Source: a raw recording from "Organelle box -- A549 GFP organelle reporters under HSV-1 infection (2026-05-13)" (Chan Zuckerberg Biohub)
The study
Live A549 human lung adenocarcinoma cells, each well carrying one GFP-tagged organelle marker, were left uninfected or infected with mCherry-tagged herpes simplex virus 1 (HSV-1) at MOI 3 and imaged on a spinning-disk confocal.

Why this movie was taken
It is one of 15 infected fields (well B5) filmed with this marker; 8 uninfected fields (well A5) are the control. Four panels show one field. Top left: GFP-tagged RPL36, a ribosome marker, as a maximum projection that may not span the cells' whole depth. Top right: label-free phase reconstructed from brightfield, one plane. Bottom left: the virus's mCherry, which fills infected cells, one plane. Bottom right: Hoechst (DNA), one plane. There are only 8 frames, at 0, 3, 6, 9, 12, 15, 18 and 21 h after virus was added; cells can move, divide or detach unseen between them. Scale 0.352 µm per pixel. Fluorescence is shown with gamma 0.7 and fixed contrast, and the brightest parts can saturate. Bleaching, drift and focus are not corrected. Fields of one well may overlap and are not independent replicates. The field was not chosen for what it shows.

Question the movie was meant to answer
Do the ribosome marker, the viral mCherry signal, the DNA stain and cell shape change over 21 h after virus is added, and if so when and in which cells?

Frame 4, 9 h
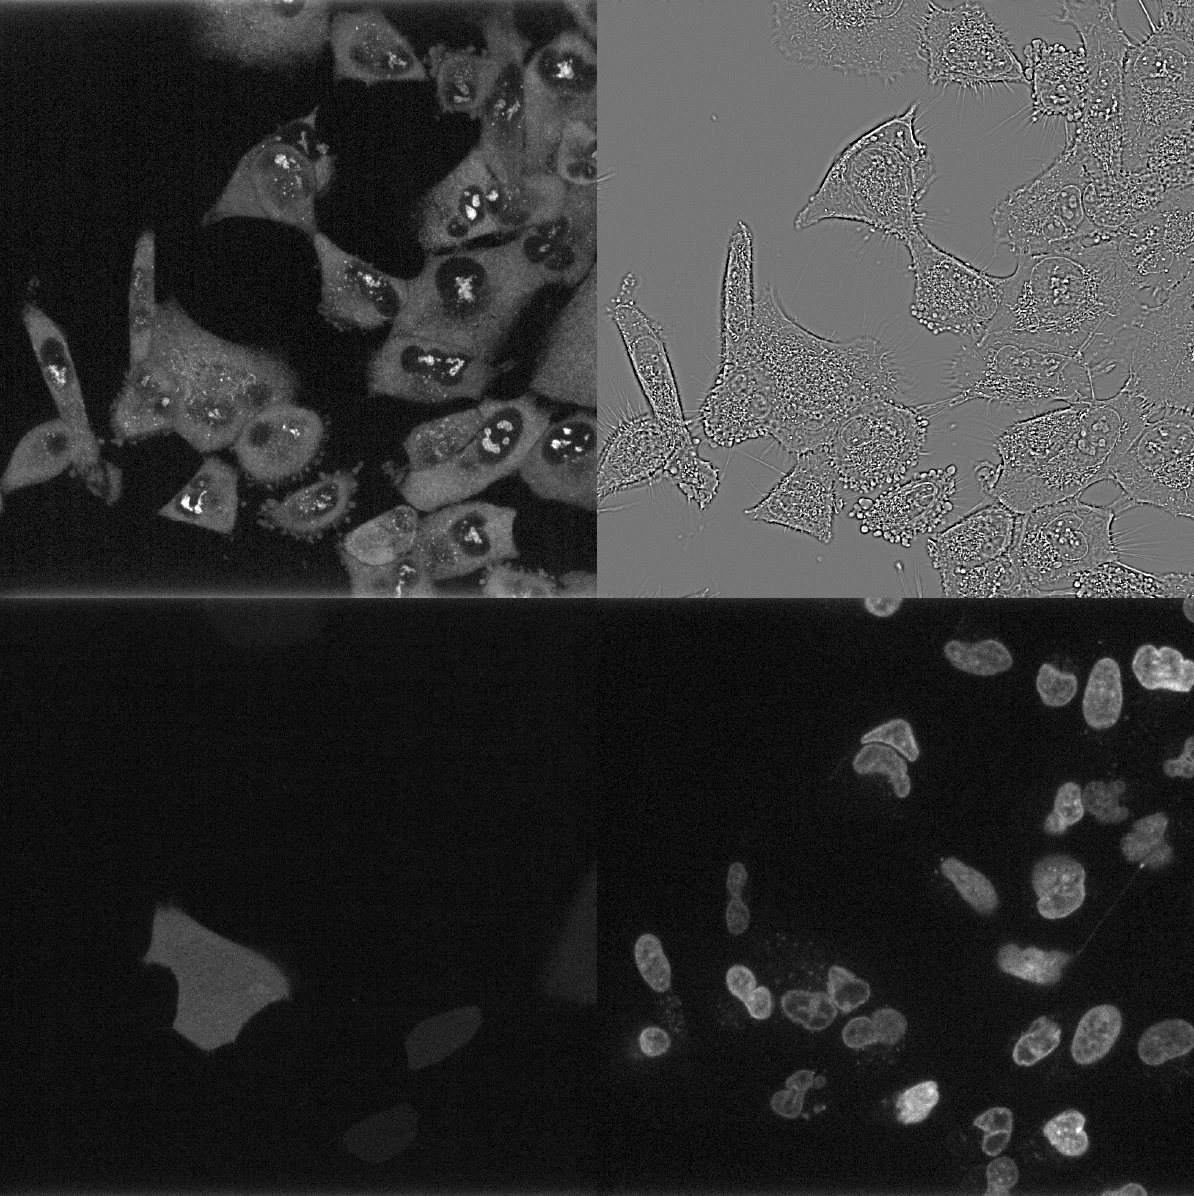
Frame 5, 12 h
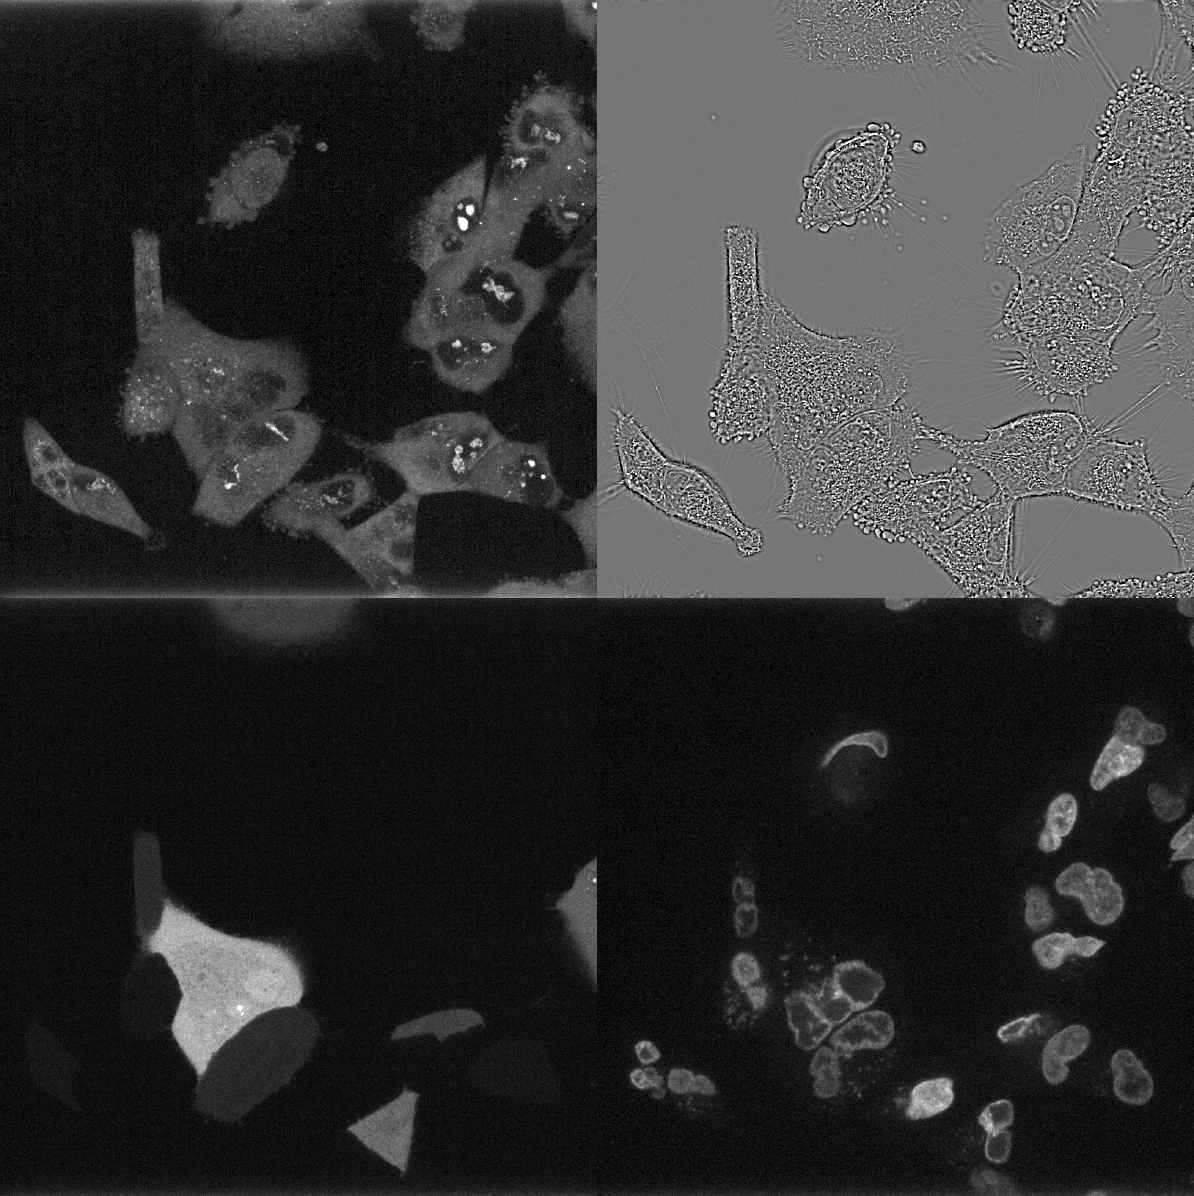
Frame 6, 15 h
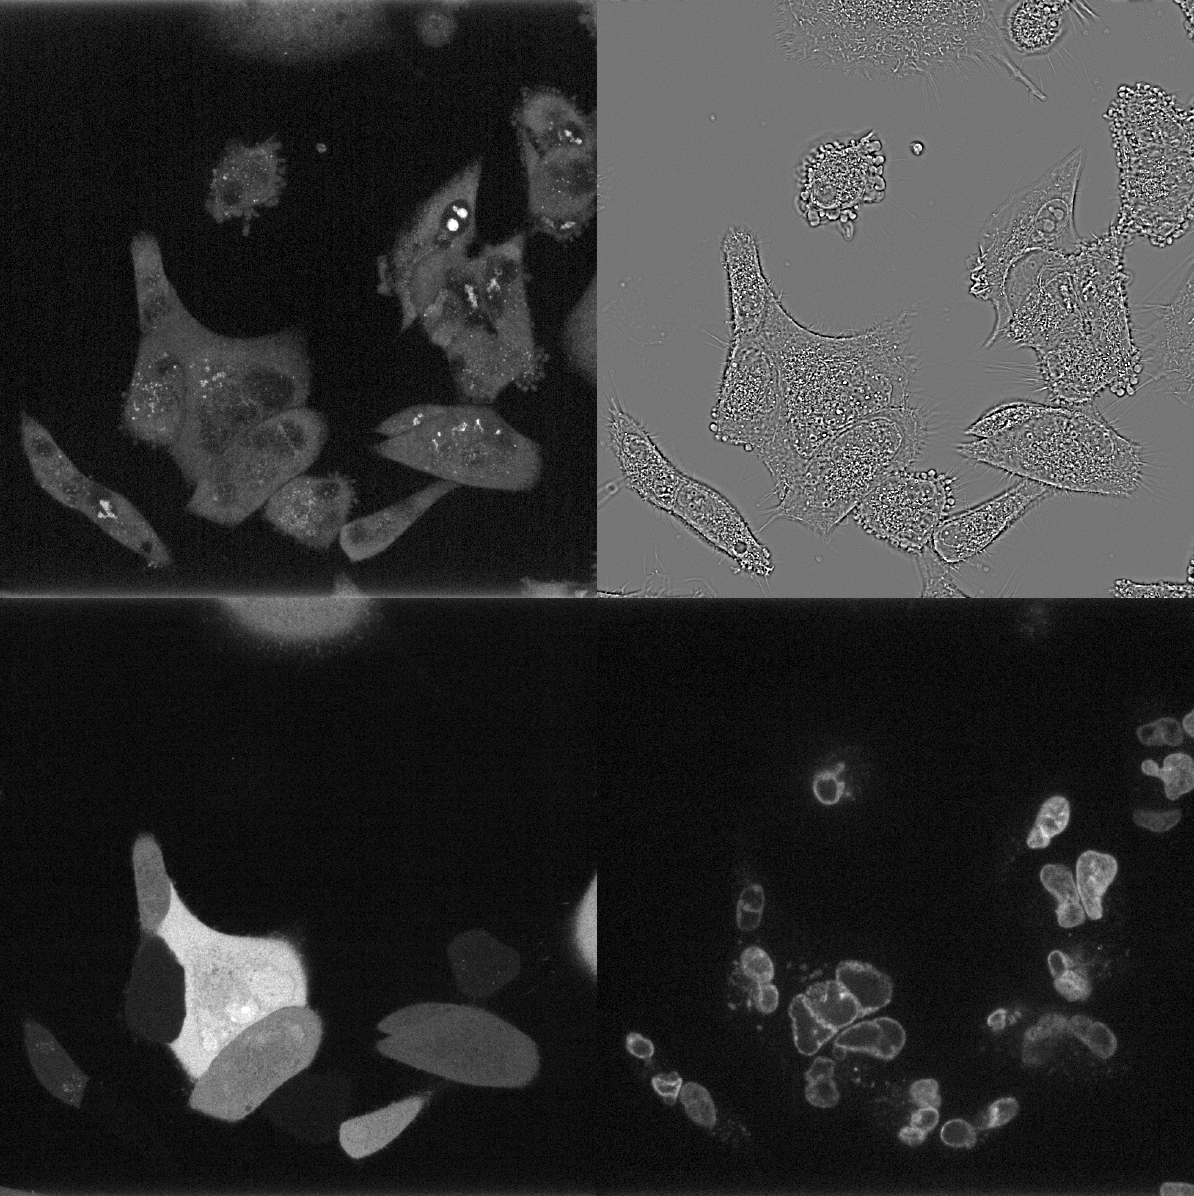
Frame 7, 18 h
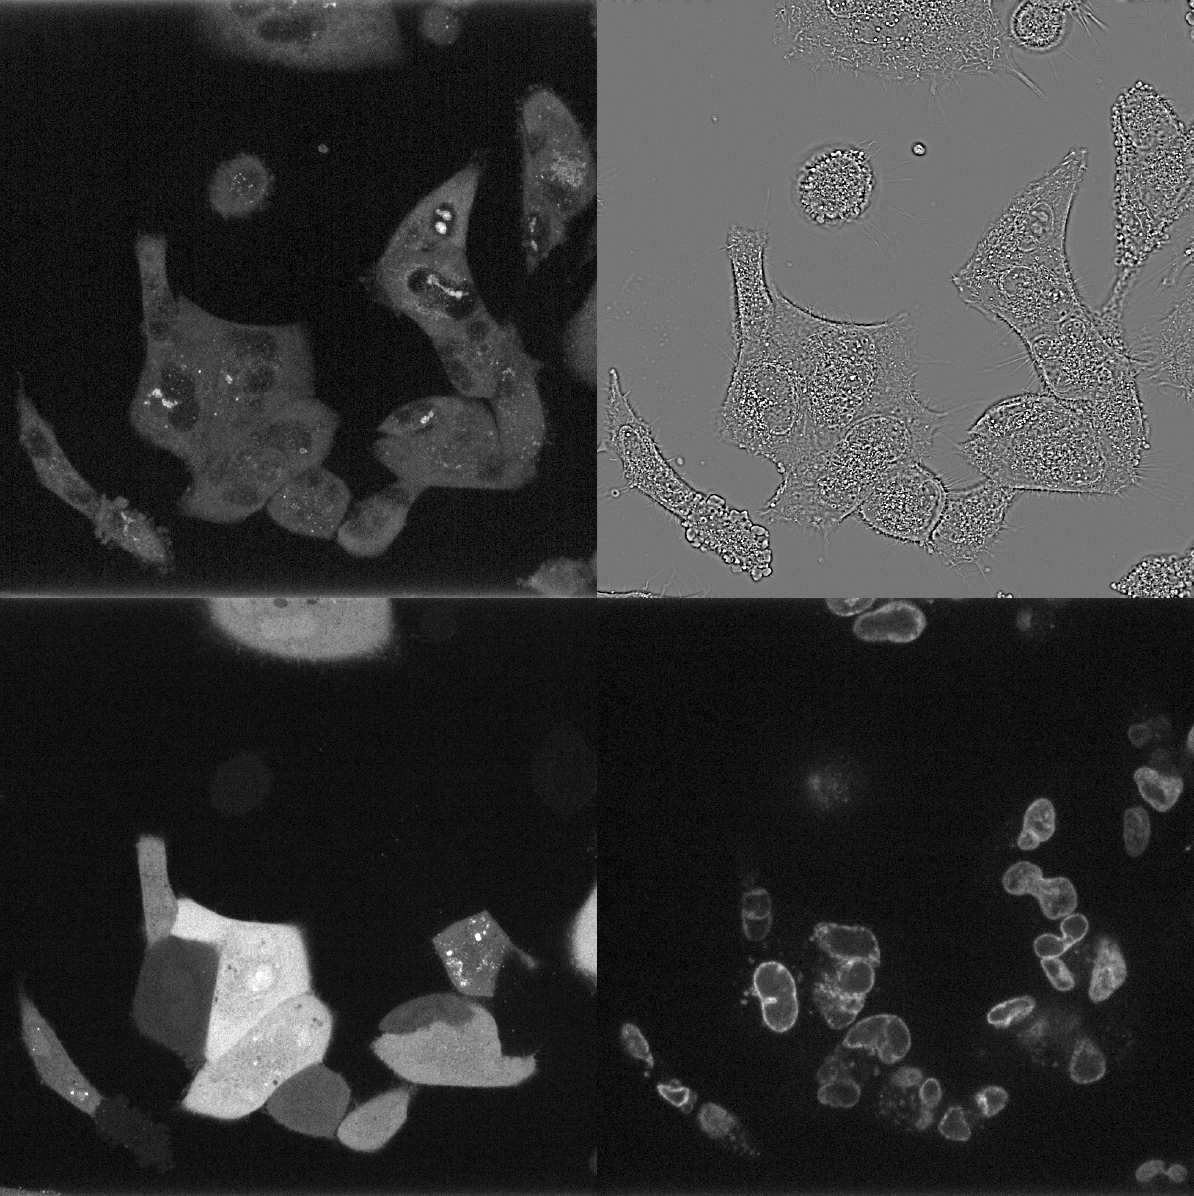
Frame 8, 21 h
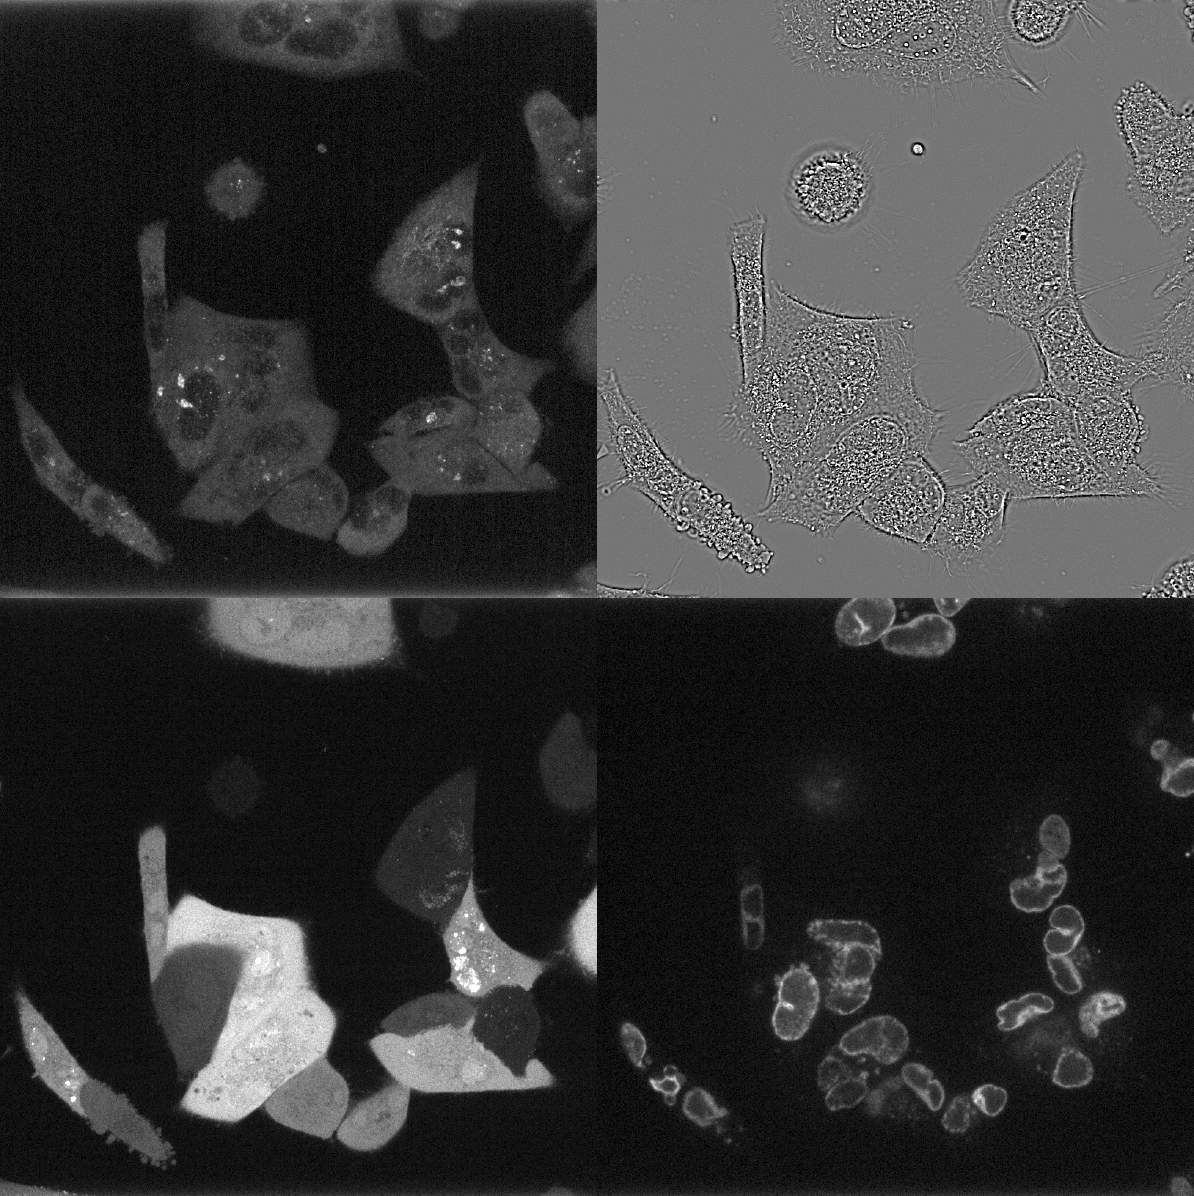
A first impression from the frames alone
One infected cell's reporter stalls at low level for about 9 h while its touching neighbour overtakes it. Frames: the thin cell is clearly mCherry-positive at 12 h, ahead of its neighbour. The two match at 15 h. At 18 and 21 h the neighbour is much brighter, and the thin cell has hardly changed. It stays attached with a sharp boundary, so it has not lysed or fused. Known: MOI 3 gives a spread of genome doses, and host defence or shutoff can limit expression. Inference: infection in the thin cell may have been restricted after it began (a low-dose, abortive or repressed state, or loss of translation) rather than merely delayed. Late onset alone would not give an early start followed by a plateau.

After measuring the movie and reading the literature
Infected cell's virus signal levels off early
One herpes-infected cell made its virus-encoded red protein before the cell beside it but levelled off at a low amount while the neighbour became three times brighter; 6 of 24 cleanly followed comparison cells also levelled off, though only 2 of them at so low a level.

What could not be tested comes first. Whether infection in this cell was restricted needs viral-protein, host-response and translation readouts; whether its total reporter stalled needs full-depth mCherry. Neither exists here, so the cause is untested.

What is seen, in one pair: a small thin A549 cell became mCherry-positive before the large cell touching it, yet ended about three times dimmer. Linearised values are 40, 104, 127, 133, 149 at 9 to 21 h for the thin cell and 13, 130, 385, 482 at 12 to 21 h for the neighbour, stable to moving the measuring spot except at 12 h, when the cell is a sliver. Other channels follow the same thin cell. The neighbour could be either of two 12 h cells or both fused; both were dimmer then. The flat stretch is about six hours, not nine.

Projection or excerpting: mCherry is a single plane, not a projection. That plane, and overlap with neighbours, could have produced part of the plateau; visible in-plane total signal rose 2.5-fold from 12 to 21 h, against a true stall but unreliable. The three-hour interval hides events. Display gamma and saturation do not explain it.

Is this cell special? Of 24 clean comparison tracks in four infected fields, 6 are as flat from 15 to 21 h, so levelling off is common; only 2 are also this low, in two of the three other infected fields. In one of those, two touching cells near-equal at 12 h ended at 156 and 957. Two further candidates were dropped because their brightness converged as if they had fused. Against the ordinary reading, the thin cell slowed more between 12 and 15 h than all 20 measurable tracks, was the dimmest at 21 h of five cells bright by 9 h, and kept a nucleolar GFP body.

Its DNA stain has high contrast from 9 h (CV 0.37, rising to 0.54; two mCherry-negative nuclei 0.25 and 0.27), but my rim/centre test did not show a ring. I infer only that its nucleus had changed, which weakens a very early block but not a later restriction.

The nearest opened work, PMC5161387, plots single-cell mCherry HSV-1 curves with mostly stable ranks, occasional switches, and levels tied to the number of genomes starting infection. Staggered onset (PMC5671993) and single-cell steady states (PMC7326776) are also known. What is left is one adjacent pair reversing order. Ordinary variation remains most likely, about 0.6; restriction about 0.15. No claim extends beyond these cells in one well.

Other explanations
1. Restriction, repression or translation loss after onset (first reader). For: early start, extreme slowing, low plateau, retained nucleolar GFP. Against: slow rise continues; a few other cells do likewise. Chromatin contrast is already high at 9 h and rises (CV 0.37 to 0.54; 2 mCherry-negative nuclei at 9 h 0.25 and 0.27; neighbour 0.38 and 0.46 at 18-21 h), which argues only against a block before nuclear change. Needed tests (ICP4, ICP8, gC, IRF3, ISG, OPP) cannot be run here. About 0.15.
2. Geometry or optics: one mCherry plane, thin cell partly covered at 12 and 15 h, integrated signal rising 2.5-fold. Against: signal fairly even across the body at 15-21 h; nucleus in plane at 18-21 h. About 0.2 as main cause of the apparent plateau; the full-depth test cannot be run.
3. Identity swap of the thin cell: GFP, phase and Hoechst agree at each frame, but frames are 3 h apart. About 0.03. Fusion of the two 12 h neighbours could have helped the neighbour's rise; not excluded.
4. Bleaching or saturation: cells under the same light keep rising and the thin cell is far from saturation. About 0.02.

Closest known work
PMC5161387 (passages opened), nearest: Vero cells with CMV-promoter mCherry HSV-1 followed for 16 h, single-cell curves plotted; fluorescence tracks viral gene expression and number of genomes starting infection; most cells keep their level, under 10% switch between lowest and highest groups at MOI 100, less distinct at MOI 10. Same: persistent per-cell differences, some rank changes. Differs: what is left as new is only an adjacent A549 pair whose order reverses, with plateau followed to 21 h.
PMC5671993 (passages opened): mCherry HSV-1, onset differs by more than 3 h at MOI 5. Differs: monitored only 10-12 h.
PMC7326776 (passages opened): single-cell ICP4-YFP rises to a peak near 8 h, then a steady state. Differs: autoregulated viral protein.
PMC6570482 (passages opened): variable onset and rate; antiviral programme in rare abortively infected cells. Differs: no late plateau in the passages read.
PMC12153267 (passages opened): late-protein heterogeneity and progeny threshold; sorted populations.
PMC10901367 (passages opened): heterogeneous kinetics in drops.
PMC5138200, PMC10374626, PMC7948757: search hits only, not opened.

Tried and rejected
A nuclear rim/centre test went against my first claim that the thin cell's nucleus is a hollow ring like those of bright cells: hand-boxed values are 1.03, 1.18, 1.10, 1.01 (9, 12, 18, 21 h) against 1.05 and 1.07 in two mCherry-negative nuclei, while the neighbour gives 1.64 and 2.05. The nucleus is small and bent, so the test may fail on it; only chromatin contrast separates it, and I withdraw the ring claim except as an impression in a check. The automatic version merged this nucleus with others at 18 and 21 h (0.70, 0.63 on merged objects) and overlapped between groups, so it decides nothing.
B_5_10 e and e2 dropped as probable fusion. Watershed labels joined or split cells and were not used for fold changes; a check crashed. One background point in a check fell on a cell and was discarded. Comparison tracks were hand-picked for traceability, not sampled at random, and the +17% cut is the thin cell's own value, chosen after measuring. B_5_13 c at 12 h is a tentative identity.

